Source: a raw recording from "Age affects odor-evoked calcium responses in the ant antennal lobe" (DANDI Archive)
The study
The authors image odour-evoked calcium signals in the antennal lobe of living clonal raider ants (Ooceraea biroi) and ask whether odour coding differs between young, nurse-like ants (about two weeks old) and older, forager-like ants (about two months old). Ants received five general odorants, two alarm pheromones or paraffin oil solvent; odours were at 3% or 48%.

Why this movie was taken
It is one trial of many, not chosen for what it shows. An 18-day-old clonal line B worker received 48% 4-methyl-3-heptanol, an alarm pheromone, triggered from 2.4 to 7.4 s. GCaMP6s in Orco-positive olfactory sensory neurons reports calcium in their axons in the glomeruli. Two-photon imaging, right antennal lobe; up is lateral, right anterior, though the picture may be rotated or mirrored. Top row: mean of 4 planes 25-70 µm deep; bottom: mean of 4 planes 85-130 µm deep. Left: fluorescence. Right: dF/F against the first 3 volumes (dark grey no change, brighter a rise, black a fall). 40 volumes, 1.21 s apart, 0-47.18 s; 0.385 µm per pixel. Only 8 of 33 planes are used, so some glomeruli are missed. Planes were aligned in x and y only; depth shifts can cause flicker or mottling, and bleaching is uncorrected.

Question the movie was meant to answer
Does calcium in the glomeruli change around the odour stimulus in this young ant and, if so, where, when and for how long?

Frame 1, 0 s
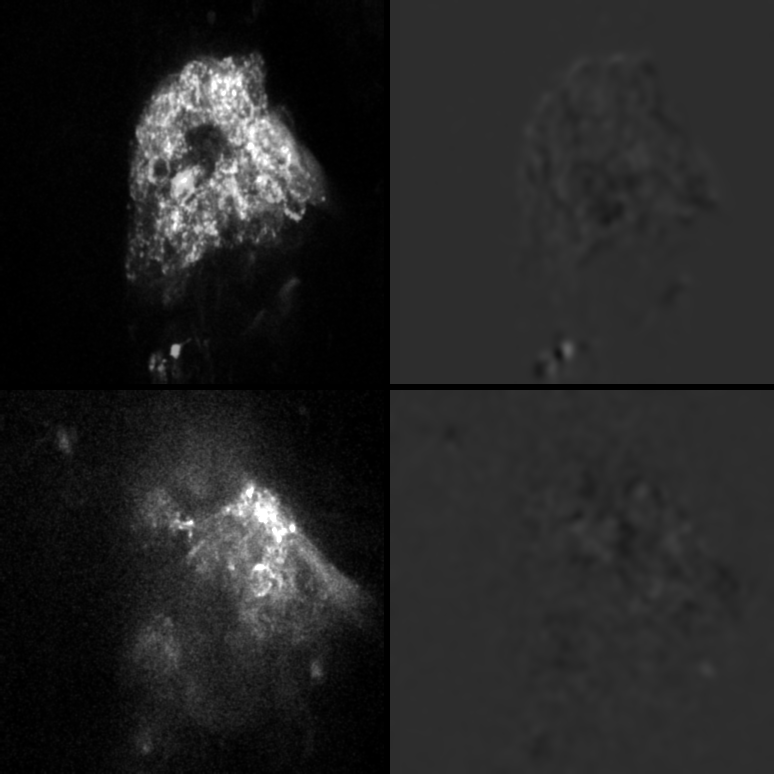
The axon terminals of Orco-positive olfactory sensory neurons fill this antennal lobe, each normally ending in a glomerulus shared by neurons that express the same odorant receptor. In the antenna, a receptor-Orco channel opens when odour binds; spikes then travel down the axon and open calcium channels at the terminals, which release transmitter onto projection neurons and local interneurons, both unlabelled here. GCaMP6s therefore reports the lobe's sensory input, not its output. The test is which glomeruli 4-methyl-3-heptanol recruits. Earlier work in this species found that alarm pheromones activate only a few of roughly 500 glomeruli.

Now, 2.4 s before the odour trigger, the lobe is at rest. Axons pack the shallow neuropil in a granular mosaic, and some outline darker cores, as expected where terminals line a glomerulus's rim. The large dark gap is probably unlabelled tissue. One compact glomerulus beside it is brighter, but resting brightness may reflect axon density or expression as much as calcium. Deeper, fibres converge on a tapering anterior bundle, probably the incoming antennal nerve. The dF/F is nearly flat, as it must be within its own baseline; the paired bright and dark spots outside the main neuropil suggest small movement rather than firing.

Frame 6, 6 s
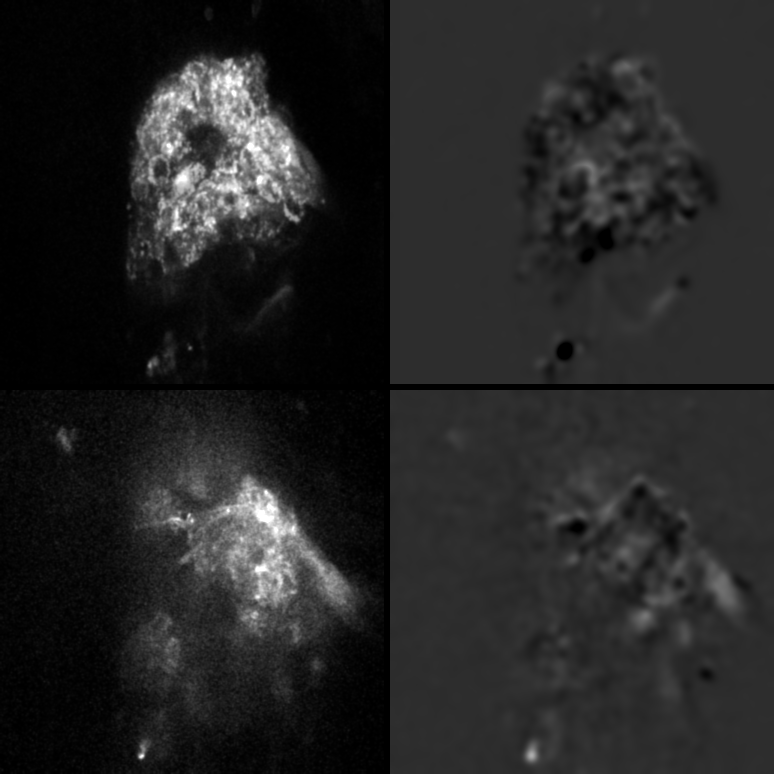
The odour was triggered about 3.6 s ago, yet no glomerulus has clearly responded; the tissue has mostly moved. The pheromone still has to travel to the antenna, so receptor input may only just be starting. A recruited glomerulus should brighten as a compact unit and keep its shape, because spikes load all its terminals with calcium. Instead, rises and falls interlace across the shallow neuropil and at the deep axon bundle's edges. Hollow rims sharpen, a fibre medial to the shallow lobe comes into view and a bright spot behind it vanishes, as if the brain shifted in depth.

One small patch at the medial edge of the deep neuropil does look compact, with terminals about 20% brighter than at 3.6 s. It is the best early candidate for input, but a fainter version appeared at 2 s, so displacement could explain it. The deep axon bundle brightens most broadly; firing axons could do that, but it flanks a dark edge and also rose around odour onset. An arc beside the compact bright shallow glomerulus recurs from about 2 s and is equally weak evidence. The shift at 6 s could be the ant moving or simply muscle or gut motion.

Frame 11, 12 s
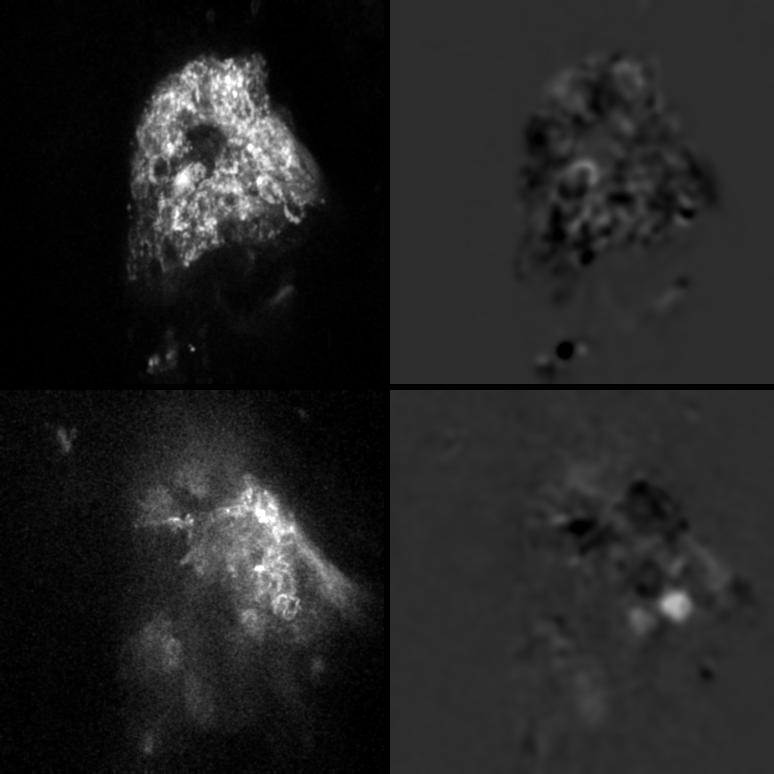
One deep glomerulus is now responding, the first convincing sign of input in this trial. At the medial edge of the deep neuropil, near the axon bundle, its terminals brighten from 7-8 s, form a compact unit roughly 10 µm across by 10 s and stay strong at 12 s, outlining a granular ring in the fluorescence. Movement does not explain this: at 10 and 12 s the surrounding neuropil matches its pre-odour appearance about as closely as the resting volumes match each other, yet this glomerulus is about twice as bright. The bundle's rise is probably displacement, since it weakens at 10 and 12 s and returns at 11 s.

A smaller neighbour farther from the bundle also brightens at 7-8 s, but it rises and falls with the bundle and is only slightly raised in the matched volumes, so its response remains uncertain.

The main rise starts about 5 s after the trigger and outlasts its end by nearly 5 s. Delivery may lag; lingering odour or sustained receptor firing, with slow calcium clearance, could prolong it. The shallow mosaic still shows no clear response, and the arc rises modestly but shifts with the tissue, which is consistent with sparse recruitment.

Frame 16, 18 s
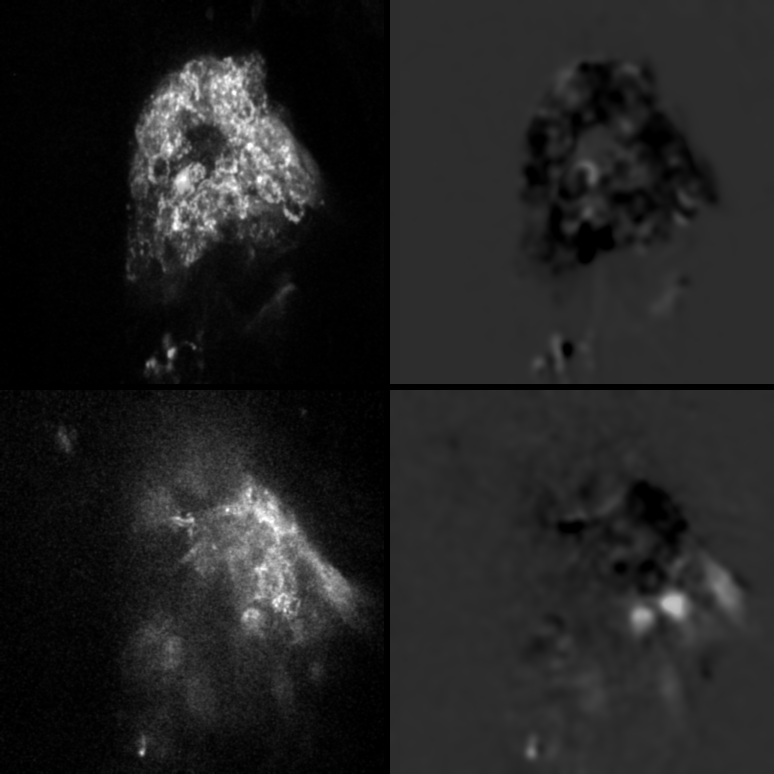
The deep glomerulus that lit up by 10 s is still holding high calcium at 18 s, over 10 s after the trigger ended, at about twice its pre-odour brightness and with only a slight decline. GCaMP6s alone usually clears within a few seconds, so its neurons are probably still firing, driven by lingering odour or slow receptor shut-off. In Drosophila, some receptor-neuron axons likewise keep prolonged calcium after an odour ends (PMC5960692). The smaller neighbour now stands out as a round, filled unit. It strengthens by 15 s, dips at 17 s and recovers by 18 s, but stays above baseline, so a second, weaker input is plausible. Its dip does not follow any fall in the main glomerulus, which hardly changes at 17 s, so displacement of one patch of terminals probably contributes.

The axon bundle still waxes and wanes, and much of the shallow and deep neuropil has darkened, the shallow lobe by about a tenth. Bleaching or a lasting depth shift explains that patchy loss more simply than presynaptic inhibition. It cannot account for the main glomerulus, which brightened while its surroundings dimmed.

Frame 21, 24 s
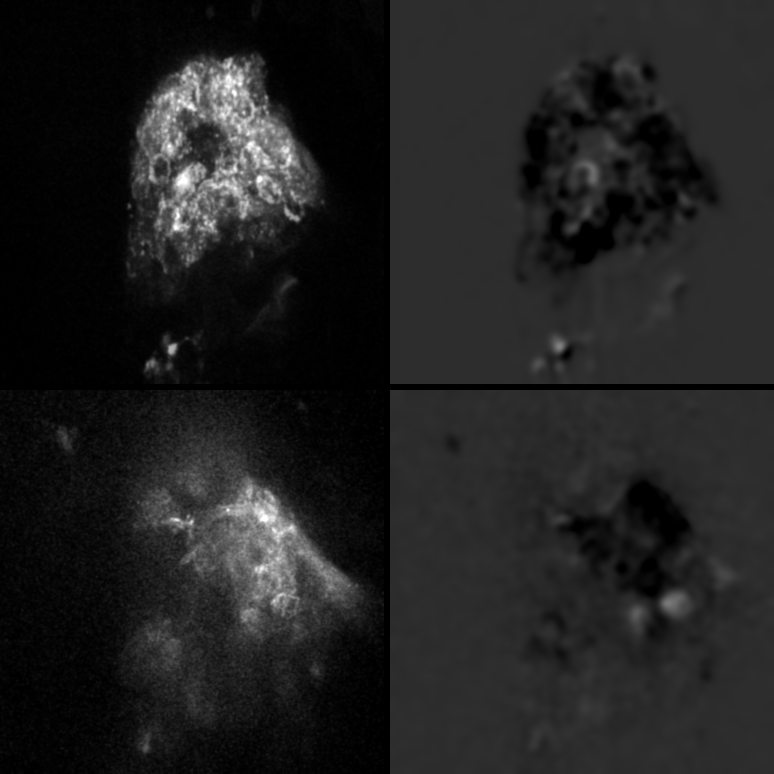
The deep glomerulus has begun to lose calcium, the first sign that its sensory input is ebbing. It stays bright through 22 s, then weakens at 23 s while its smaller neighbour stays bright and the axon bundle remains raised. At 24 s it is about 30% dimmer than at 12 s, although the surrounding neuropil looks almost the same in those two volumes, so a depth shift alone cannot explain the drop. Bleaching may account for part of it. Its terminals still outline a ring and remain about 40% above their pre-odour level. This slow release, some 17 s after the trigger ended, fits receptor neurons firing less as odour clears or receptors close; adaptation could also contribute, and the movie cannot separate these.

The smaller neighbour dims at 19 s, recovers, then nearly fades at 24 s, roughly in step with the bundle. Movement therefore accounts for much of its flicker, and whether its own input is falling cannot yet be told. The shallow arc vanishes at 21 s and returns as a partial ring by 24 s, which looks like displacement rather than odour-driven firing.

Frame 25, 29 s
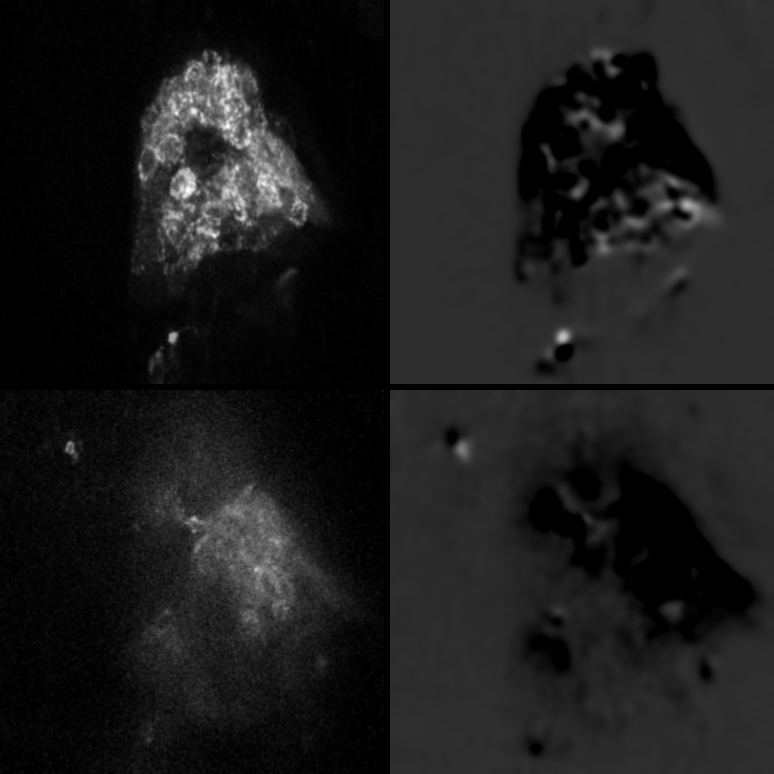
The brain makes its largest movement so far at 29 s, so the sudden darkening across both depths is not a collapse of sensory input. The axon bundle drops out of the deep planes within one volume, while shallow glomeruli show new rims and a bright band appears along the medial margin. Calcium loss would not rearrange the tissue. Muscle or gut contraction could have moved it; an alarm reaction cannot be inferred.

Until then, the deep glomerulus holds calcium above baseline, as a broad, moderately bright unit at 25 s and a brighter, less round one at 27-28 s. Its neighbour and the axon bundle brighten with it. A joint rise of all three probably reflects a different section through the tissue rather than renewed firing, and the neighbour's strong return shows that much of its fading at 24-25 s was displacement. At 29 s the site of the main glomerulus is only marginally above baseline, while the neuropil around it has darkened far more; residual calcium is possible, but the shifted tissue makes that uncertain.

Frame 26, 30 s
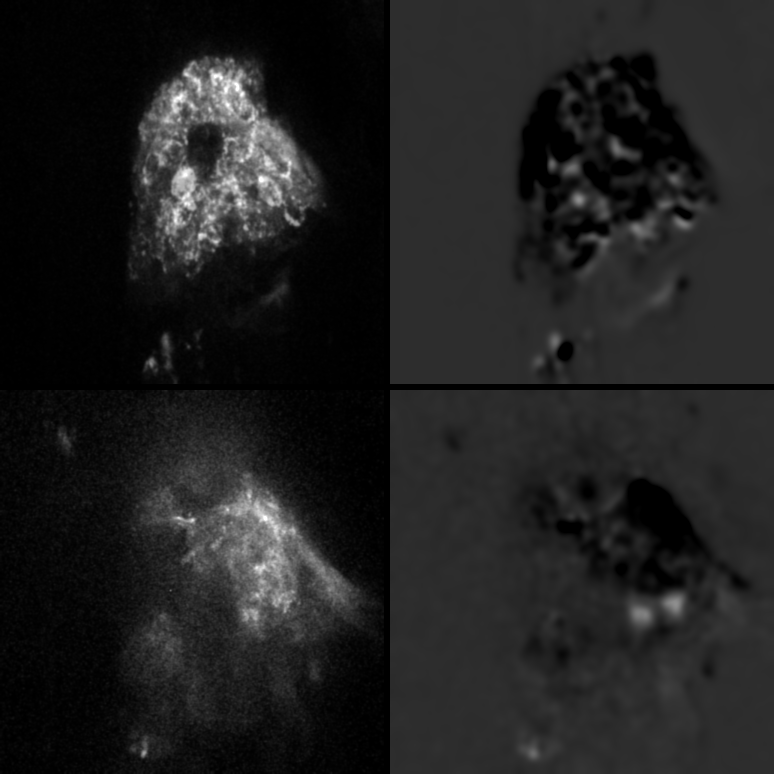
The brain is springing back, so most of the signal lost at 29 s returns as tissue re-enters the imaged planes. The antennal axon bundle reappears in the deep planes within one volume, the shallow neuropil closes around its unlabelled gap again, and much of the deep darkening lifts. That rapid reversal supports a brief movement, probably a muscle or gut contraction, over any shutdown of sensory input. Recovery is incomplete: the neuropil beside the bundle and much of the shallow mosaic remain below baseline.

Two compact units stand out again at the medial edge of the deep neuropil, where only the main glomerulus's site was marginally raised at 29 s. They lie where the responding glomerulus and its neighbour were before the movement. Because they exceed baseline while the outer edge by the bundle stays below it, a uniform brightness change cannot explain them. Residual calcium some 23 s after the trigger ended is the simplest reading, but the altered section through their terminals makes its amount uncertain; one volume cannot show renewed firing.

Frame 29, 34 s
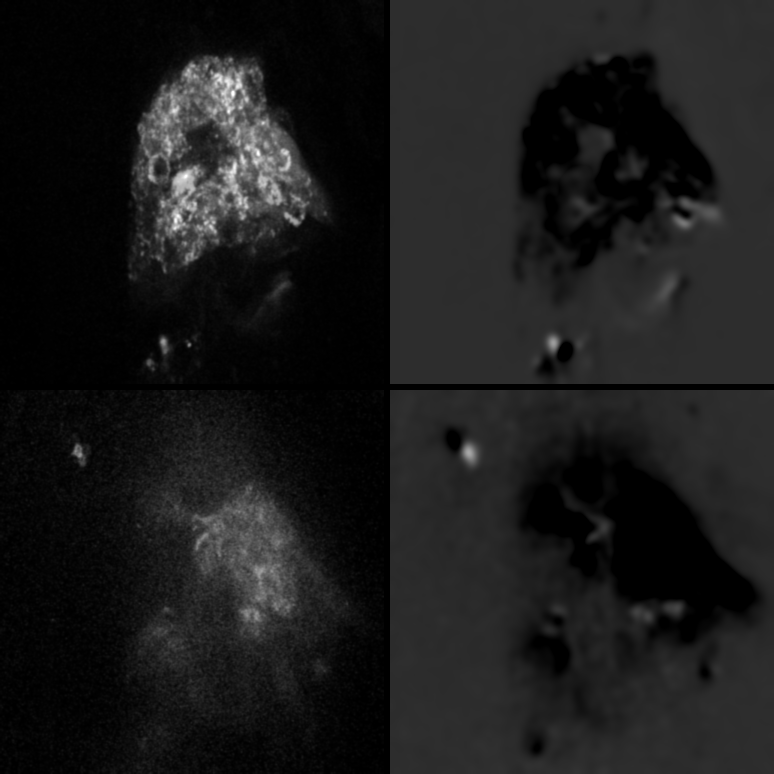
The brain settles for about two volumes and then lurches again, so the broad darkening at 34 s once more reflects displaced tissue rather than silenced receptor neurons. The antennal axon bundle stays in the deep planes through 33 s and is almost gone one volume later. A small labelled structure outside the lobe jumps sideways, and a hollow rim, probably of a glomerulus, appears at the shallow lobe's edge. A second strong shift about 5 s after the first suggests repeated muscle or gut contractions.

The calmer volumes are more informative. At 31-33 s the shallow mosaic recovers only to about 85% of its starting brightness, much as before the 29 s movement, so bleaching or a lasting depth offset still fits the slow loss. Both deep units are raised at 31 s. By 33 s the smaller neighbour is only slightly above baseline, whereas the main glomerulus, nearer the bundle, remains about a third above its pre-odour level, as bright as at 24 s. Calcium is therefore still clearing slowly from the main glomerulus, or low firing maintains it. Both remain faintly positive at 34 s, but that shifted volume cannot show continued firing.

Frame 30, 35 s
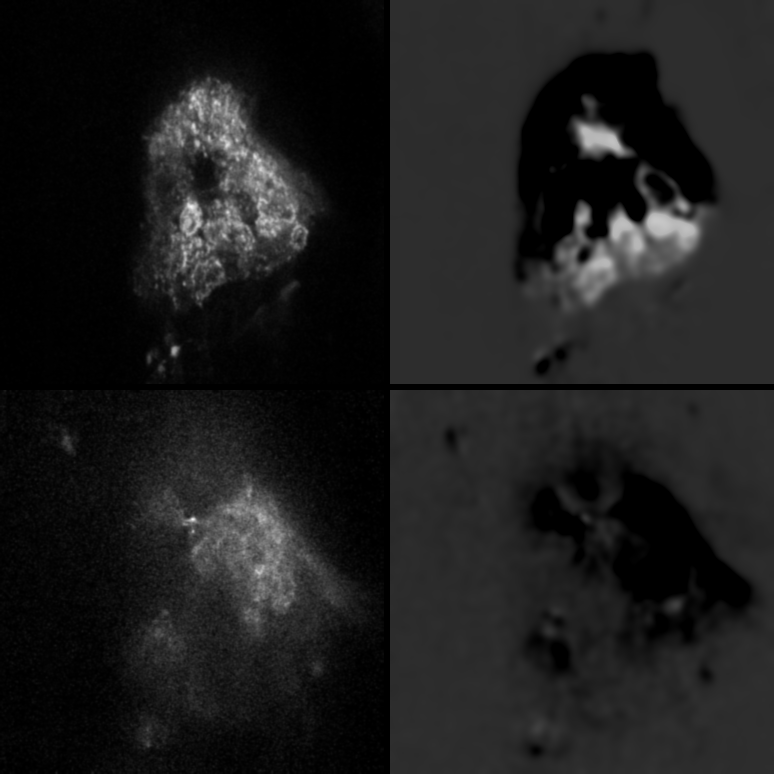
The shallow brain moves further at 35 s, so the strongest rise yet in its planes is displaced tissue, not a late alarm-pheromone response. The shallow lobe slides about 12 µm medially, taking its unlabelled gap and the compact bright glomerulus with it. Labelled axons now fill the gap's old position and space beyond the former medial margin, while the lateral edge has lost tissue. The narrower outline and new rounded, rimmed glomeruli suggest a different depth as well. The deep neuropil is within about 1 µm of its usual position in the same volume. The lobe is deforming, or the movement was brief enough to catch only the planes scanned at that instant. Muscle or gut contraction remains the likely cause, and odour-driven firing would not carry the gap along.

The rims make the glomerular layout clearer: terminals ring several paler cores, as suggested at 0 s. In the deep planes, the antennal axon bundle partly reappears but stays well below baseline. The smaller neighbour is no longer distinct, and the main glomerulus nearer the bundle is only faintly positive. That fits declining calcium, but this much displacement prevents a test.

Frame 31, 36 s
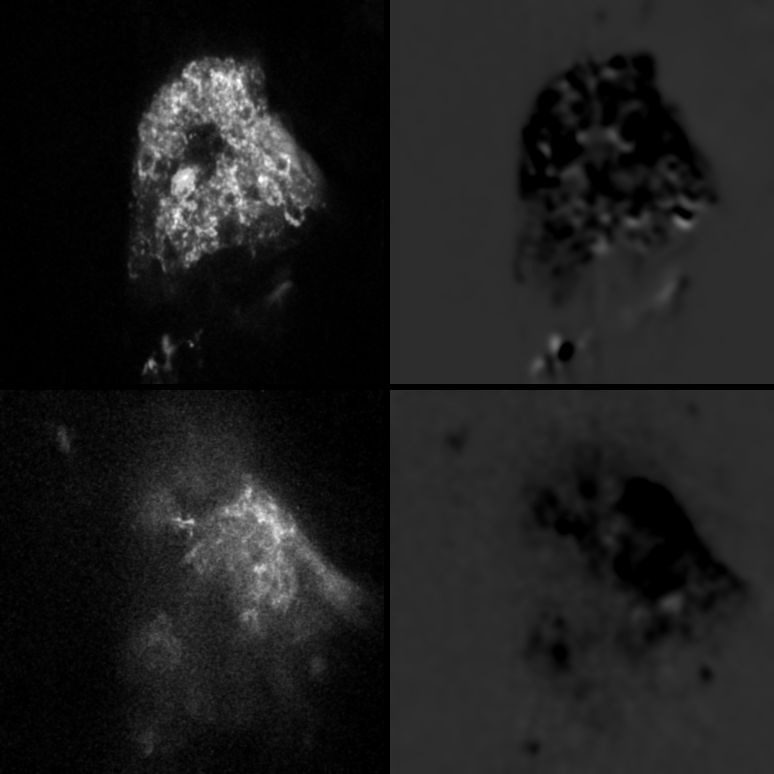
The brain springs back laterally within one volume, and the strong shallow rise at 35 s goes with it, confirming that displaced tissue rather than a late alarm-pheromone response produced it. The unlabelled gap and the compact bright glomerulus return together toward their earlier positions, and the medial band of apparent activity breaks into fine light and dark mottling. That glomerulus changes from a rim around a paler core to a nearly filled unit, yet stays close to its own baseline; a different section through its terminals explains this better than a burst of firing.

Recovery is only partial. In the deep planes the antennal axon bundle is sharper and brighter again, but its lateral side and much of the adjacent neuropil remain below baseline, so the depth is probably still off or bleaching has taken a share. The small faint patch that persists at the medial edge lies at the main responding glomerulus; its neighbour is no longer distinct. The main glomerulus is now close to its pre-odour brightness while its surroundings are about 30% dimmer, which fits calcium that has mostly, but perhaps not entirely, cleared.

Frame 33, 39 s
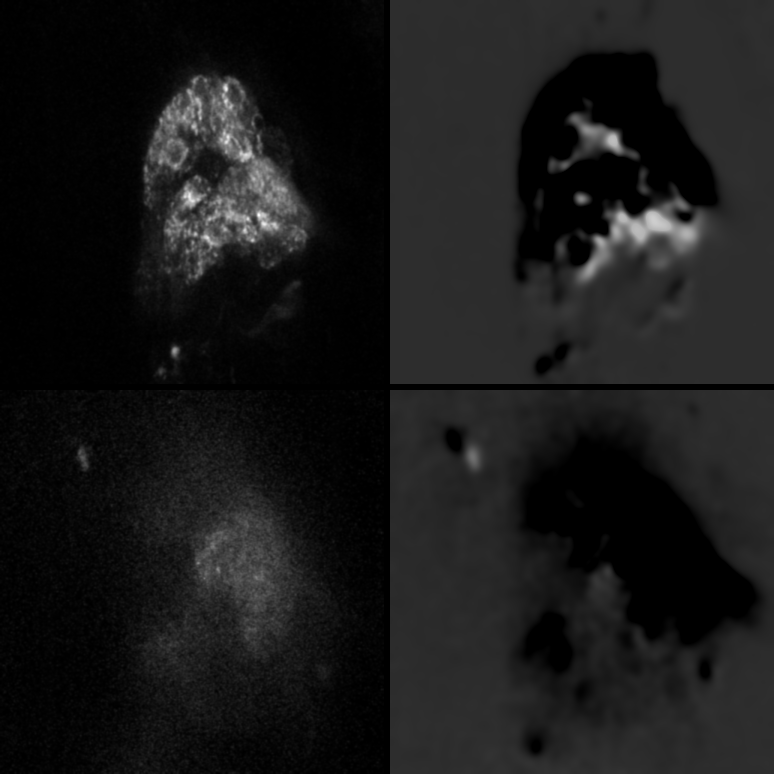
The brain holds nearly still for one volume and then lurches again at 39 s, so this new mix of shallow rises and deep losses is displaced tissue, not receptor firing. The lobe shifts medially by roughly 9 µm with its unlabelled gap: axons fill the gap's former lateral part and push past the old medial margin, exactly where dF/F rises. A ringed glomerulus appears posterior to the gap and the compact bright glomerulus shrinks, so depth changes too. The antennal axon bundle vanishes from the deep planes, leaving diffuse neuropil. After shifts at 29 and 34-35 s, this third one suggests contractions recurring about every 5 s, probably of muscle or gut; three events cannot prove a rhythm.

The calmer volume at 38 s is more useful. Two small patches at the earlier responding units are faintly positive, the main glomerulus more so, but both are far below their earlier strength. Their calcium has probably mostly cleared, though incomplete realignment leaves this uncertain. The broad deep haze at 39 s is not compact enough to count as renewed input.

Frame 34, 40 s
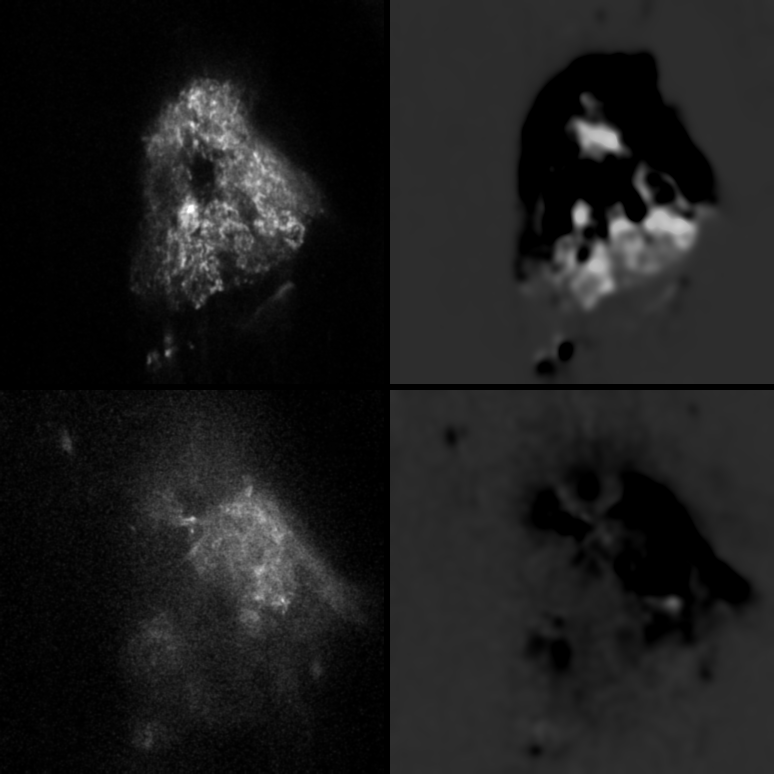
The brain recovers only in part, and unevenly, so the larger medial rise in the shallow planes is still displaced tissue rather than new receptor firing. The compact bright glomerulus and the lobe's medial margin move further medially, about 11 µm from rest, and dF/F rises where axons now fill space outside the old margin. The ringed glomerulus posterior to the gap disappears and the gap narrows, so the planes also cut a different depth. Meanwhile the antennal axon bundle partly returns, the deep neuropil comes back to within about 1 µm of rest, and the small structure outside the lobe moves back near its baseline position. The tissue is therefore probably tilting or deforming as a contraction relaxes, unless a brief movement was over before the deep planes were scanned.

In the deep planes, one small patch rises at the site of the main responding glomerulus. Residual calcium is possible, but bright terminals have just re-entered there while the surrounding neuropil stays well below baseline, so I would not call this renewed odour input.

